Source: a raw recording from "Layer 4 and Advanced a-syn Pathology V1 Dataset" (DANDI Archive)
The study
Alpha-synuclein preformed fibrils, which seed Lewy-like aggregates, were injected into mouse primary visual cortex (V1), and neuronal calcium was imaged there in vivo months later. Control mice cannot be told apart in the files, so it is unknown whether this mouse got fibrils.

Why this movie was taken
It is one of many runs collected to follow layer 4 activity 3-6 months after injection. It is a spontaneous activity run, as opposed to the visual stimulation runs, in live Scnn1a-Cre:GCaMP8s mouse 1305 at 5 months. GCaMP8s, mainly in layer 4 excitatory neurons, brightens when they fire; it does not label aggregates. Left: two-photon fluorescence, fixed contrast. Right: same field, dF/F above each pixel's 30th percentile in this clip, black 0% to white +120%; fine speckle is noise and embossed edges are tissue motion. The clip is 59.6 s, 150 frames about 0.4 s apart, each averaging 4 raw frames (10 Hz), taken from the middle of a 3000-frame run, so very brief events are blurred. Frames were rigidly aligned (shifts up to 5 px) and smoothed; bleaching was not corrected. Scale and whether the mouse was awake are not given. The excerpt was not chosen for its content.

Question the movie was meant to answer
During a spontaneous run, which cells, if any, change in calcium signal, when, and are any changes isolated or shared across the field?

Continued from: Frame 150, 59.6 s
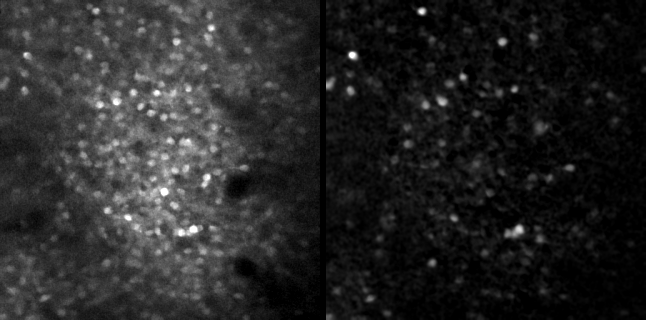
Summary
Layer 4 excitatory neurons in V1 excite one another, receive thalamic drive and are restrained by inhibition. Their spiking admits calcium, which brightens GCaMP8s. Throughout this minute the population stayed mostly sparse, as activity passed among small, changing sets of neurons. A peripheral patch brightened together at 3.2 s and mostly subsided by 5.6 s. Upper neurons then held signals for seconds, and about ten rose together near 16.0 s around one cell's strong burst. A weak shared rise crested near 18.8 s, followed by sustained activity beside the large vessel. Lower neurons were recruited from about 29 s under the strongest background rise of the clip, and a touching pair was intense by 34.8 s. Lower-row cells were active again at 46.0, 48.8 and 51.6 s and traded dominance at 54-57.6 s, while upper neurons switched on separately, some as late as 58.8 s. Seconds-long plateaus probably reflect repeated spiking. Background rises could be neuropil activity or motion, and none became a network burst.

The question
Partly answered. Many individual somata change, both in the dense region and outside it, with staggered onsets. Isolated events are clear: the lower-flank soma at 39.2 s and the isolated lower soma at 57.6 s each brightened while the background fell. Some changes are local and shared, as in the peripheral patch (3.2 s), the upper group (16.0 s), the lower touching pair (34.8-36.0 s) and the lower row (51.6 and 56.4 s). Weak rises across the field appear near 18-19.2, 21-22.4, 31-35, 48.8, 51.6-52.0 and 59.2 s, reaching at most about 10% mean dF/F, and motion or focus shifts could explain part of them. At most about 19 of some 245 cells were strongly raised at once (near 52 s), no more than expected if cells fired independently; the same mouse's grating run and another of its spontaneous runs clearly exceed chance. Averaging blurs fast timing, and pathology cannot be assessed.

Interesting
1. Lower-row neighbours repeatedly become active and exchange dominance (39.2-40.8 and 54-57.6 s). This could reflect a shared input with local competition, or simply independent firing. The exchange is fairly certain, its mechanism is not. Correlating demixed traces over the full run against shuffled data, then stimulating single cells optically, would test it.

2. One central soma is the most persistently bright raw cell, at the display ceiling almost throughout, yet is mostly weak in dF/F. It can still respond: its dF/F reached about 100% near 52.0 s. It may fire tonically, hidden by the percentile baseline, or have strong expression or disturbed calcium handling. The brightness is clear, its cause is a guess. Nuclear filling, targeted recording and later aggregate staining could separate these.

3. Weak shared rises recur and collapse within seconds. They might reflect arousal or common thalamocortical drive, but confidence is low because mesh texture often accompanies them. Comparing neuropil traces with pupil, locomotion and motion estimates, plus a calcium-insensitive reference channel, would help.

